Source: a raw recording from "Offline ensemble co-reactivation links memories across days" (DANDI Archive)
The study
The authors image neurons in dorsal CA1 of the mouse hippocampus through an implanted GRIN lens with a head-mounted one-photon Miniscope, alongside EEG/EMG. Mice explore a neutral chamber, receive weak or strong foot shocks in another chamber two days later, then are tested on following days. The study asks whether reactivation of neuron groups after learning links memories formed on different days.

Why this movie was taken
It is one of many recordings, made to follow neurons across learning, home cage and tests; it was not chosen for what it shows. Wild-type male Ca_EEG3-4, freely moving, is back in the neutral chamber 3 days after weak (0.25 mA) shocks; no shocks here. Neurons express GCaMP6f (brighter with calcium when they fire). Left: fluorescence, vessels dark. Right: dF/F against each pixel's 25th percentile in the clip, -3.1% (black) to +106.2% (white); brain movement can also outline vessels. The excerpt covers 57.75 s of a 5 min session, 173 frames about 0.33 s apart, each averaging 10 raw frames, pixels binned 2x2; no motion or bleaching correction. Scale not recorded. Brief freezing bouts were scored between 23.3 s and the end.

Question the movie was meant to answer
Which CA1 neurons are active in the neutral chamber, when, and does activity differ between movement and freezing?

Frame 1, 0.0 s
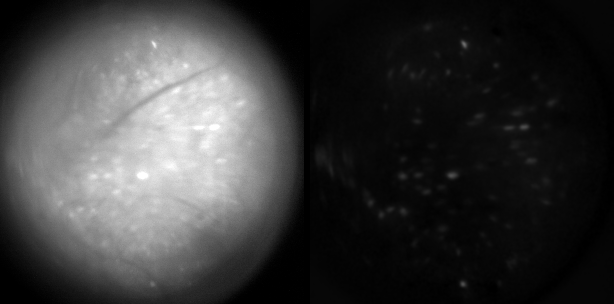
The tissue is dorsal CA1 of the hippocampus, where pyramidal neurons lie packed in a thin cell layer, viewed through the GRIN lens. Each pyramidal cell integrates input from CA3 and entorhinal cortex, while local interneurons limit how many fire together. In other work, many of these cells fire at particular places, so sparse, changing groups represent a context. Spikes open voltage-gated calcium channels; calcium binds GCaMP6f, which brightens quickly and fades more slowly. In mouse cortex with virally delivered GCaMP6f, the signal halved in about 0.35 s (PMC4177405), but clearance takes longer after heavy firing or strong expression, so each signal is a delayed, smoothed trace of firing. The recording asks which cells are recruited in the neutral chamber, three days after weak shocks elsewhere, and whether recruitment changes when the mouse freezes.

No freezing has been scored yet, so the mouse is probably moving or quietly awake. Dozens of scattered, soma-sized spots already sit above their own baselines, with the strongest in the central field, in a pair nearby and near the lens margin, while most of the tissue stays near baseline. This fits a sparsely active population with calcium left from recent bursts. One frame cannot separate that from a slight brain displacement or early bleaching, which could also lift many cells at once. Dark blood vessels crossing the tissue give fixed landmarks for judging movement.

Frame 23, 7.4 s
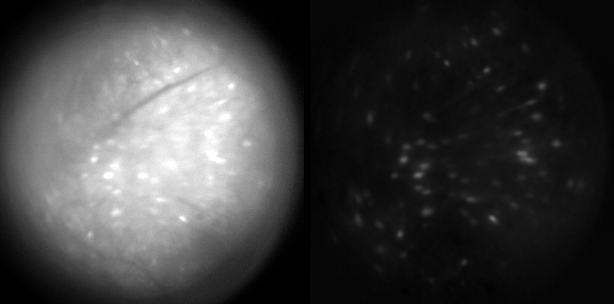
CA1 is passing activity from one sparse group of neurons to another. After a quieter second or two, a cluster just beyond the large vessel and an adjacent pair on the opposite side of it brighten by 3.7 s, then fade over the next few seconds. Other cells are recruited by 6.0-7.4 s, including a tight group on the far side of the central cell. The central cell peaks near 0.7 s and then sinks smoothly, taking about 4.5 s to lose half its signal where most cells here take one to three. It therefore either kept firing weakly or clears calcium unusually slowly; nothing in its fall suggests a second strong burst.

The vessel barely moves while neighbouring cells rise and fall at different times, so most of these signals are calcium transients. This weakens the earlier concern about displacement or bleaching. Changing place and sensory input, with local inhibition limiting each group, could drive this turnover, but without the mouse's position place coding remains a guess. No freezing is scored yet, so this is a pre-freezing reference.

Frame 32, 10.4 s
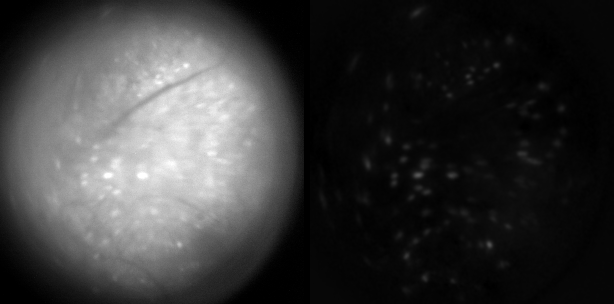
CA1 recruits a wider set of neurons for about a second, then quiets while the active group changes again. Many somata are elevated together at 8.1-8.7 s: a cell on the side of the original central cell away from the lens margin, which came on just after 7 s, is now the brightest in the central field, an adjacent pair beside it rises, a cell nearer the lens margin follows, and the group beyond the large vessel strengthens. Several cells active at 7.4 s fade meanwhile. By 10.4 s most of these signals have weakened, yet the original central cell, almost dark by 8.4 s, fires again from about 9.1 s and is bright once more, which calcium decay alone cannot do.

The broad background in the raw fluorescence also drops. Summed neuropil and out-of-focus calcium probably fell with population firing, though a small focus shift could contribute, and the faint arc of spots near the lower vessels may partly reflect this. The large vessel holds its place, so the staggered somatic changes still read as activity. The wide recruitment coincides with the most vigorous body movement so far (7.6-9.5 s), so locomotor or sensory drive followed by feedback inhibition could produce the rise and fall, but neither is measured here. No freezing is scored yet, so population activity fluctuates without it.

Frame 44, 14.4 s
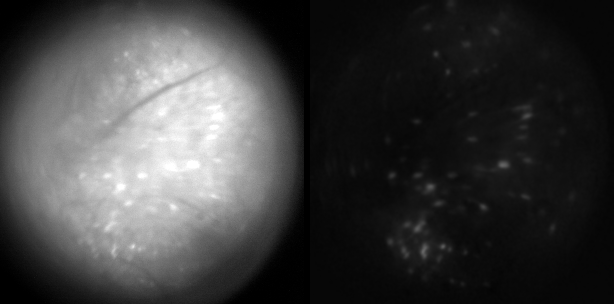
CA1 recruits two different groups in succession, with a quieter gap between them. At 11.1 s many somata rise together around the persistently active central cells and toward the lens margin, along with the diffuse background, as in the 8.1-8.7 s episode. From 11.8 to 13.8 s most of this group dims smoothly. That fits firing that has slowed or stopped while calcium is cleared and GCaMP6f unbinds; a typical cell here loses half its signal in about 1.5 s, so a soma still glowing a few seconds after its peak need not be firing.

A new group replaces it. Near the lower vessels a few cells light up at 13.1 s, and by 14.4 s about a dozen neighbours have joined within a local haze, probably neuropil and out-of-focus cells. One cell on the opposite side of the central group also turns on at 13.1 s and stays bright, suggesting sustained firing. The large vessel stays put, so displacement explains little, though a local focus change could add to the cluster. Shared input could recruit neighbours together, but this is a guess. All of this precedes scored freezing.

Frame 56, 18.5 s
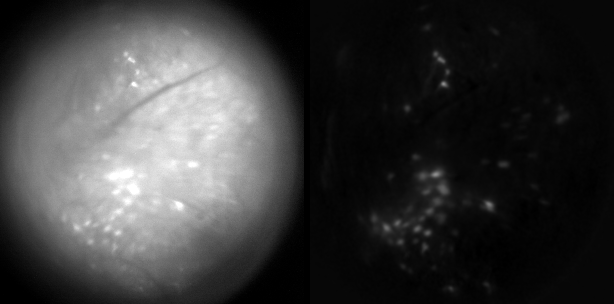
CA1 keeps the cell group near the lower vessels engaged for several seconds, then recruits new cells around it. That group gains members and brightens to about 15.8-16.5 s, with haze around it, then partly dims while other cells on its flank nearer the lens margin come up. Its persistence suggests repeated firing across the group rather than one shared burst. Because its cells peak at different times while the large vessel holds still, the local focus change I raised earlier becomes a weaker explanation.

From 17.8 s a second group switches on between this cluster and the central cells, along with one strong cell to its side. Beyond the large vessel, a short chain of small spots brightens almost together; these could be coactive neighbours or parts of one neuron. Meanwhile the central pair, joined by its second cell at 15.1 s, fades, as do cells toward the opposite lens margin. Changing input with local inhibition could drive this handover, still before scored freezing.

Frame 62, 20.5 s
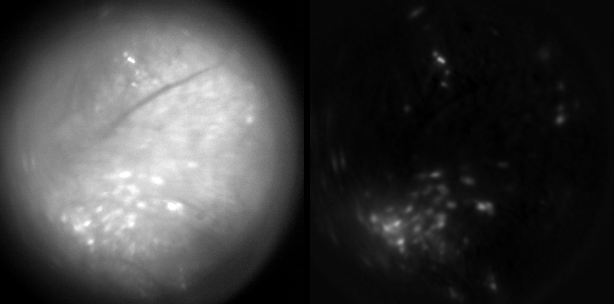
CA1 shifts from slow turnover to an abrupt local burst. Until 20.1 s, the group between the lower cluster and the central cells mostly dims over about 1.5 s, as calcium clears from cells firing less. A few cells come up meanwhile: one on its flank, a partner beside the strong cell, and one near the far lens margin. The chain beyond the large vessel does not fade as a unit: one spot stays bright while others dim, which favours separate cells over one neuron.

By 20.5 s, within a single frame, the lower cluster brightens together, new cells appear on its flank, and haze spreads toward the lens margin. With the large vessel still, this fits near-synchronous firing, with neuropil and out-of-focus cells adding the haze, though a local focus shift could contribute. In quiet wakefulness, sharp-wave ripples recruit CA1 cells this way, but without the EEG that is a guess. Scored freezing is still almost three seconds away.

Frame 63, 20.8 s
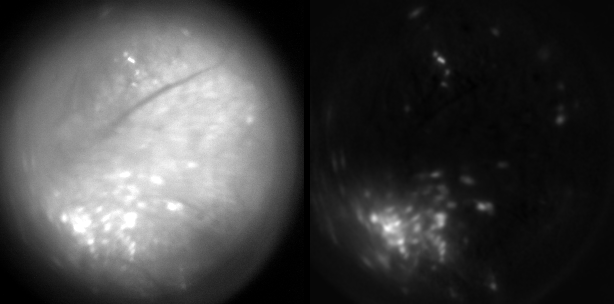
CA1's local burst is still building: the lower cluster brightens further, and more of its neighbours join. A row of cells on the flank toward the lower vessels, barely visible at 20.5 s, is now clearly active, the paired somata above it strengthen, and elongated signals rise toward the lens margin. Haze thickens around the cluster's core, probably summed neuropil and out-of-focus somata. The cells between this cluster and the central field stay level or dim slightly, so recruitment is local rather than a rise across CA1.

Continued growth suggests ongoing or repeated firing. A single brief sharp-wave ripple, which I guessed at, becomes less sufficient, though one that began late in the previous averaged frame could also look like this. The large vessel holds its place, but faint vessel outlines in dF/F hint at slight movement, too small to explain so strong and patchy a rise. Scored freezing is still about 2.5 s away.

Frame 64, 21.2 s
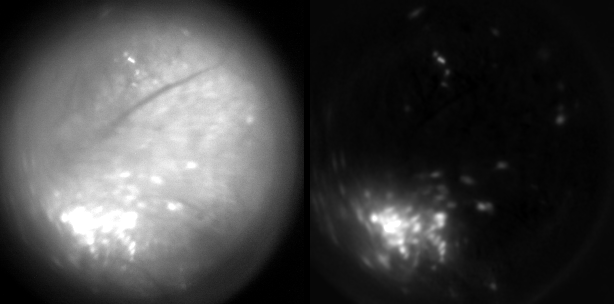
CA1's local burst intensifies for a third frame, now concentrated in the lower cluster's core. Somata that were separate at 20.8 s merge into a nearly continuous bright patch, and cells between the core and the flank pair strengthen. Haze thickens toward the lens margin, consistent with calcium in neuropil and out-of-focus somata. The core now reaches the top of the dF/F scale, so its peak and individual cells are hard to read.

GCaMP6f rises within roughly 100 ms of a brief burst, so growth over most of a second points to continued or newly recruited firing, further weakening the single-ripple guess. The flank row and pair still rise but more slowly than the core, while the strong pair beyond them dims, so drive remains local. In other work, CA1 expressing GCaMP from high-titre virus can generate abnormal calcium microwaves 200-300 µm wide that travel at 5-25 µm/s (PMC11265795), and seizure-like activity can also recruit dense neighbours; both are possible, but no travelling front is visible yet, since the whole cluster has risen almost together. The large vessel holds still, and scored freezing is about 2 s away.

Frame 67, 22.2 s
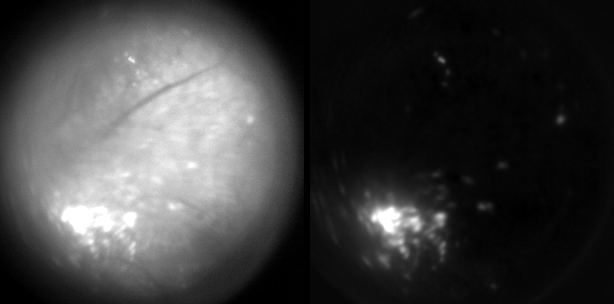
CA1's local burst passes its widest extent and starts to shift instead of simply growing. At 21.5 s the core, its haze and the flank are all near their brightest. At 21.8 s the whole cluster dips, a small part of this being a drop in background across the field. By 22.2 s the flank pair, the flank row and the cells on the lower-vessel side are still falling, whereas the core holds and the side facing the large vessel begins to recover. Calcium is probably clearing where firing has slowed, while cells on the other side keep firing or fire again.

This lopsided change, with the large vessel nearly still, keeps an abnormal calcium wave possible. The rise argues against a slow front, however: nearly nine-tenths of the cluster had passed half its peak by 20.8 s and the rest by 21.5 s, so its cells were recruited almost together and now differ mainly in how long they fire. The core is at the top of the dF/F scale, which hides detail there. The strong pair beyond the flank keeps fading, so the rest of CA1 is not joining. Scored freezing is still about a second away.

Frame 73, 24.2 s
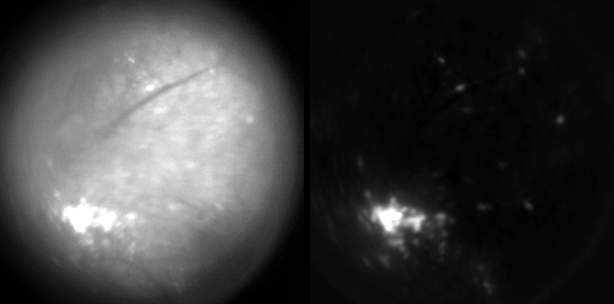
CA1's local burst stops spreading and subsides from its edges inward, while sparse firing resumes elsewhere. The flank pair and row continue the decline they began at 21.8 s, losing half their signal in roughly one to two seconds. The core does the opposite: the patch at the top of the dF/F scale widens to 23.5 s, as single cells on the side facing the large vessel brighten by 22.8 s and one on the bridge toward the flank pair follows, and only by 24.2 s has it shrunk, with cells re-emerging as haze thins. The centre of activity moves by only about one soma diameter and no front advances beyond the cluster, so staggered or renewed firing within a fixed group fits better than a travelling wave.

Two cells near the large vessel's end appear at 22.8 s, another beside it strengthens from 23.5 s, and a small group near the lower vessels emerges by 24.2 s. The vessel looks slightly sharper, so a focus shift may help, but the staggered timing favours new firing. The burst began, and its flank faded, before the first scored freezing bout (23.3-24.1 s), so freezing onset cannot have triggered either. The core, still widening as that bout began, starts to fall as it ends.

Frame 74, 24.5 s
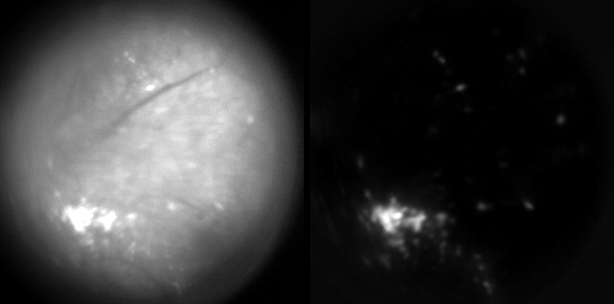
CA1's local burst is now decaying in its core, where calcium is probably being pumped out of cells whose firing has slowed. Within one frame, most of the core falls below the top of the dF/F scale and its merged patch separates into soma-sized signals. One cell on the side facing the flank pair stays at the limit, so it either fired longer or started with more calcium. The flank pair and dimmer outlying cells change less. The core therefore follows its flank by about two seconds, although the scale limit still hides how individual core cells declined.

Elsewhere, sparse recruitment continues. The small group near the lower vessels gains a few members, and a spot beyond the large vessel gains a bright partner, while the diffuse background falls. With the vessel steady, new local firing is the likelier explanation. The first scored freezing bout ended at 24.1 s, so this frame lies just after it. The core's fall began near the end of that bout but the flank's began well before it, so the fading as a whole cannot simply be assigned to freezing.

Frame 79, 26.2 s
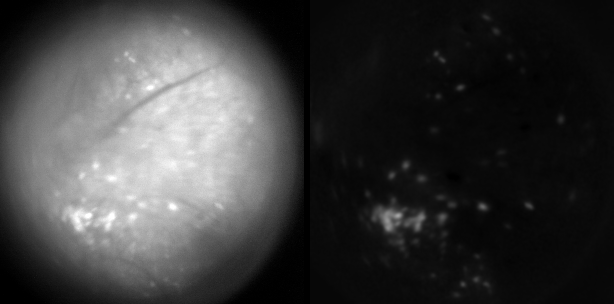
CA1's local burst keeps winding down while sparse firing resumes around it. The core and the neighbouring bright group dim smoothly together, keeping their cell pattern and dropping below the top of the dF/F scale by about 25.2 s. They remain well above baseline at 26.2 s, nearly two seconds into the fade, but they halve about every 1.7 s, close to the pace of isolated cells in this field. Ordinary clearance by pumps and buffers from a high starting level is therefore enough to explain the lingering signal, without an exceptional calcium load or continued firing.

The group near the lower vessels gains members within a local haze at 25.2 s, then partly dims. Three separate cells on the side facing the large vessel follow: two at 25.9 s, with the third clear by 26.2 s. Dark tissue separates them from the core, so this looks like independent recruitment rather than a spreading front. The large vessel stays put. These cells activate after the first freezing bout has ended, in a stretch without scored freezing.

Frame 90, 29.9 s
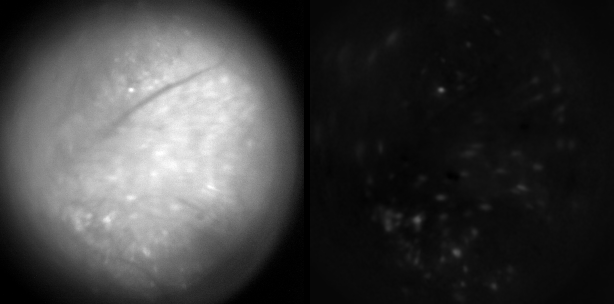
CA1 is returning to sparse, shifting activity as the local burst's calcium clears. The core falls almost steadily throughout, yet its cell pattern remains above baseline at 29.9 s, about six seconds after it began to shrink. Ordinary clearance from a high peak accounts for most of that tail, but one soma in the neighbouring bright group brightens again from 27.2 s, triples by 28.2 s and then fades. At least some burst cells therefore fire anew while their neighbours keep declining.

Of the three separate cells facing the large vessel, one peaks near 26.9 s and all then fade without recruiting a front. Other neurons take turns: an elongated signal near the lens margin lights up around 26.5-26.9 s, a small group on the core's lower-vessel side switches on at 27.5 s and peaks near 27.9 s, and by 29.9 s a bright cell appears beside the large vessel, another near the lower vessels, and faint ones across the central field. The vessel holds still, favouring turnover in firing. No freezing is scored in this stretch, so the turnover does not need it.

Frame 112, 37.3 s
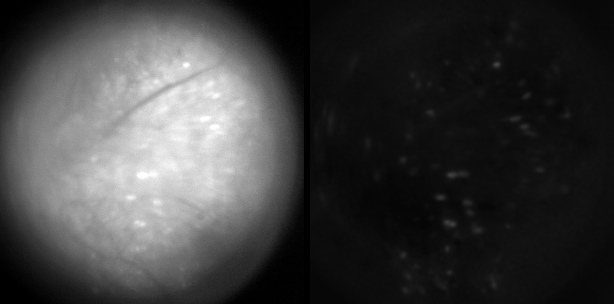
CA1's burst cells have finally returned close to baseline, and sparse groups again take turns. The burst core and its neighbouring bright soma fade steadily and are barely visible by 33.6-34.9 s, about ten seconds after the core began to shrink, with no sign of the burst restarting. Calcium clearance therefore ran to completion, with no lasting calcium elevation of the kind injured cells might show.

Recruitment moves among separate cells nearer the lower vessels. A close pair appears by 31.2 s, peaks near 32.2 s and dims over several seconds. A cell beside it comes on at 32.2 s, starts to fade, then fires again to its strongest at about 34.6-34.9 s. A loose ring of about ten cells near the lower vessels lights up around it at 34.2 s and mostly fades by 36 s, and two more somata follow at 35.9 s. By 37.3 s these are weaker and an adjacent central pair is active. Cells near the large vessel's end also turn over from 32.2 s. The vessel holds still, so changing input and local inhibition probably drive this turnover. It runs through one freezing bout (32.4-33.4 s) without an obvious break, and the ring forms about a second after that bout.

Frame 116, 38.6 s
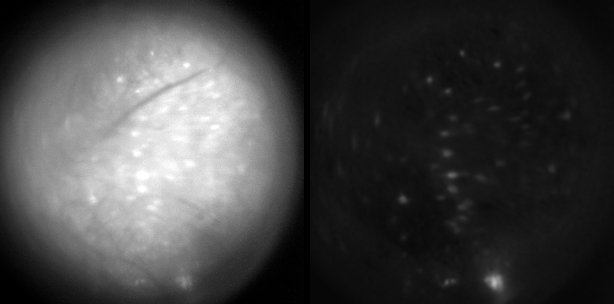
CA1 recruits a broad but sparse set of neurons almost together, alongside a strong local burst near the lens margin beyond the lower vessels. The local source comes first: it brightens within a haze at 37.6 s and is strongest at 38.3 s, below the top of the dF/F scale, probably from one or a few strongly firing somata plus neuropil and out-of-focus cells. By 37.9 s, separate cells rise across the field: a row running from the large vessel's end through the central group, several beyond that vessel, and a lone cell to the side.

No front crosses the dark tissue between them, so shared excitatory drive is likelier than spread from the margin. The landmarks shift little, although slight movement could add faint signals. By 38.6 s, the row and the lone cell stay high while others fade, including the close pair nearer the lower vessels. This differing persistence fits renewed firing in some cells and calcium clearance in others. The source and the broad recruitment start within a half-second freezing bout (37.5-38.0 s) and outlast it. A ripple or changing behaviour could supply the drive, but one overlap with so short a pause cannot show that freezing is linked to it.

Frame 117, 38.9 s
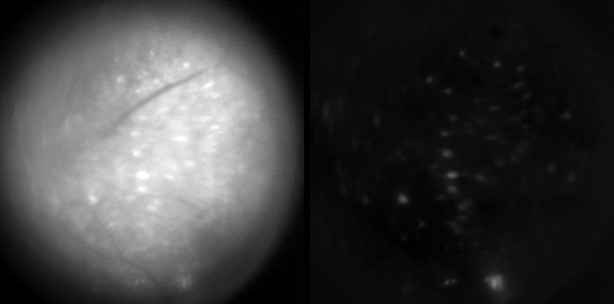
CA1's broad co-activation is now subsiding, with a few cells outlasting it. The margin source beyond the lower vessels dims and its haze shrinks, while the cells trailing from the central row toward it weaken together and the diffuse background falls. This fits population firing that has slowed, so summed neuropil and out-of-focus calcium drop while pumps clear the somata.

The decline is not uniform. The lone cell to the side holds its level or rises slightly, and the brightest cell of the row barely changes, so both probably fired again or longer. Two dim somata near the lone cell also come up: one on the side facing the margin source, essentially absent at 38.6 s, and one on its far side. The somata keep their positions, so displacement is unlikely to explain these opposite changes. One frame is too short to show whether the newcomers begin the next group, and nothing here ties them to freezing.

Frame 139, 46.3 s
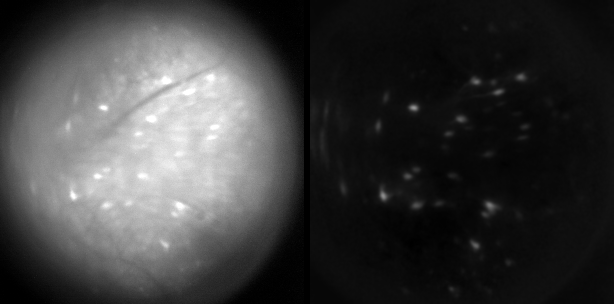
CA1 passes activity through several small groups and then settles on fewer, stronger cells. The margin source fades to less than half its peak by 40.3 s, leaving separate somata that take turns near the lower vessels until about 45 s. The lone cell fires up to 39.6 s, then fades by 42.6 s. A newcomer at or close to the one seen beside it at 38.9 s also peaks near 39.6 s, so it did join the next group.

From 43.3 s cells light up beside the large vessel, beyond its end and near the opposite lens margin, and several keep climbing for about two seconds and remain bright at 46.3 s, probably through repeated firing. A tight cluster near the lower vessels flares with haze by 45.0 s, but only part of it stays bright at 46.3 s. Unlike the burst near 21 s, it neither spreads nor lingers, perhaps because local inhibition contains it. Meanwhile new somata appear between this cluster and the lens margin.

The steady landmarks favour firing, though faint streaks along the large vessel may reflect slight movement. The group that starts at 43.3 s does so at the onset of a freezing bout (43.2-44.0 s) and is still active in the next (45.3-46.7 s), while the cluster's flare at 45.0 s falls between them. Recruitment thus occurs in and out of freezing, as body movement falls to its lowest so far.

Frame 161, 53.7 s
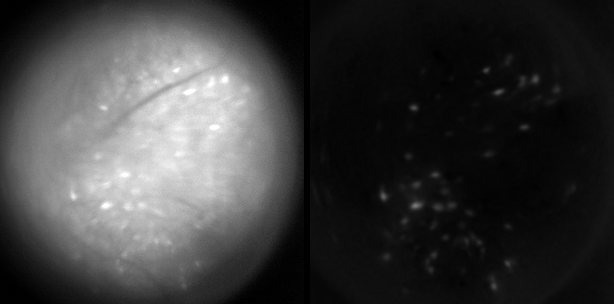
CA1 shifts activity through neighbouring groups near the lower vessels, while a few cells outside them fire repeatedly. Most of the cells bright at 46.3 s weaken by 47.7 s. By 48.7 s many somata appear within about a second, from the central side down to the tissue beyond the lower vessels. By 50.0 s the strongest activity has moved to an arc of cells nearer the lens margin, which holds to about 51.4 s and then fades. By 53.7 s cells back toward the centre have brightened.

One of these was bright at 46.3-46.7 s, brightened again more weakly near 49.5 s, had nearly vanished by 52.4 s and is bright once more, so it was recruited three times in about seven seconds. Two bright cells, one to the side and one near the large vessel's end, fade together to well under half by 49.4 s, then fire again together from 49.7 s to peak near 51 s before fading, as two cells sharing an input might. The large vessel stays put, so changing shared input with local inhibition is likelier than movement, though a local focus shift could add to the arc. The group at 48.3-48.7 s forms inside a freezing bout (48.1-49.1 s), whereas the paired refiring starts between bouts and runs into the next (50.5-51.6 s), so no step consistently marks freezing.

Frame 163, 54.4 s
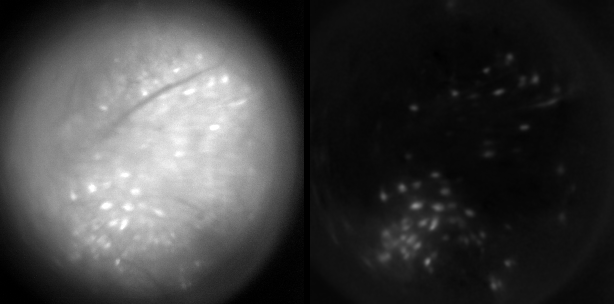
CA1 recruits a dense local group near the lower vessels, on the side facing the lens margin, within about 0.7 s. Around a dozen or more closely packed somata, mostly dim at 53.7 s, rise together within a haze at 54.1 s and sharpen into separate bright cells by 54.4 s. An adjoining pair and a few cells toward the centre climb with them. This near-synchronous onset fits shared excitatory drive, with neuropil and out-of-focus cells adding haze, and it resembles the burst's start at 20.5 s, though these cells stay well below the top of the dF/F scale.

Recruitment is selective: the brightest central cell is roughly level, while small cells on the opposite flank fade. Such opposite changes, with the large vessel steady, argue against displacement alone, though faint arcs near the margin and a streak beside the vessel's end suggest slight movement. The group switches on inside a scored freezing bout (53.7-54.8 s), when the mouse is nearly immobile, so it does not need locomotion. A ripple during immobility could supply the drive, but no electrical signal is visible here, and the burst it resembles began outside freezing.

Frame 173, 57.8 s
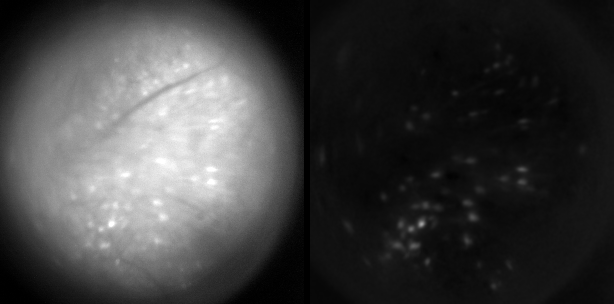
CA1 lets the dense group dissolve into a few strongly active cells, then recruits a new scattered set. Most of the group and its haze fade from 55.1 s, while one core soma strengthens to about 55.4-56.1 s before dimming. Two somata between it and the adjoining pair's position take over by 56.7 s, and one is still among the brightest at 57.8 s. A cell on the central side nearly disappears by 56.1 s, then brightens again by 57.1 s, so it probably fired anew.

Unlike the burst near 21 s, this group neither keeps growing nor saturates, so the resemblance I noted at 54.4 s was limited to its onset. By 57.8 s several somata toward the lower vessels and a pair farther to the side have come up within about 0.7 s, which fits a new shared drive, perhaps with local inhibition quieting the previous group. The large vessel holds still. The dense group outlasts the freezing bout it began in, which ended at 54.8 s, and its handover falls between bouts. Sparse turnover thus occurs before, within and between bouts, but each bout lasts about as long as one calcium decay, which blurs any difference.

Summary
CA1 pyramidal neurons turn CA3 and entorhinal input into sparse, changing groups of active cells, with local inhibition limiting each group. GCaMP6f reports their firing as delayed, smoothed calcium transients that typically lose half their signal in about 1.5 s here. From 0 to 18.5 s, activity passed between scattered somata, with the widest recruitment at 8.1-8.7 s, during the most vigorous movement, another wide episode near 11.1 s and a lasting group near the lower vessels from 13.1 s.

At 20.5 s, that group began a dense local burst. Its cells rose almost together, saturated the dF/F scale by 21.2 s and were widest at 21.5 s. The flank then faded while the core stayed saturated to about 23.8 s. It took about ten seconds to clear, at the ordinary pace of isolated cells, with renewed firing in at least one soma.

Sparse turnover continued around the fading burst and afterwards. Scattered cells co-activated at 37.9-38.6 s alongside a strong source near the lens margin. Another dense group rose at 54.1-54.4 s but dissolved without saturating, and a scattered set followed by 57.8 s. The large vessel stayed nearly still, so most of these changes reflect firing. Their drive remains unknown.

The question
The movie answers this partly. It shows where and when cells were active: scattered somata at 0.0 s, the dense lower cluster at 20.5-24.5 s, a row through the central field plus a margin source at 38.6 s, and a mixed set at 57.8 s. Some cells were recruited repeatedly, such as two that fired together near 45 s and again near 51 s.

It shows no clear difference between movement and freezing. After 25 s, about 27 of 325 spots were active on average during freezing and 25 outside it, and new cells switched on at similar rates (4.1 and 3.6 per frame), within chance given only 22 freezing frames. Large events fell both ways: the burst began outside freezing with little movement, the 37.9 and 54.1 s groups inside bouts. Bouts last about one second, shorter than a calcium decay, so a modest difference could be missed. Cell identity, place coding and any link to the shock memory also remain open.

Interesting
1. Neighbouring cells burst together from 20.5 s and the core held its calcium high for about three seconds. This could be intense physiological firing, seizure-like activity or an abnormal calcium microwave of the kind seen with high viral GCaMP expression (PMC11265795). A confined, plateau-like patch fits a microwave; near-simultaneous onset, and a centre that moved only about one soma diameter, do not. I am confident of the event but not its cause. Aligning the EEG and comparing lower GCaMP expression would test this.

2. The tissue near the lower vessels repeatedly recruited dense groups (14.4, 20.5, 54.4 s), and smaller dense events light up the same region in this mouse's home cage, shock chamber and novel chamber. Local shared input or heightened excitability could explain this, as could better focus or stronger expression there. My confidence that the region is prone to it is high; the cause is open. Motion-corrected cell extraction and post-mortem expression maps would separate these.

3. The diffuse fluorescence tended to rise and fall with body movement here and in the novel chamber, only weakly in the shock chamber, whereas the number of active cells did not follow it here. It was low around the burst, when the mouse moved little, and cells outside the cluster had already been declining since about 9 s, so the burst need not have suppressed them. Movement-related neuropil input could explain this, as could focus or blood-volume changes. My confidence is moderate. A calcium-insensitive reference channel would test it.

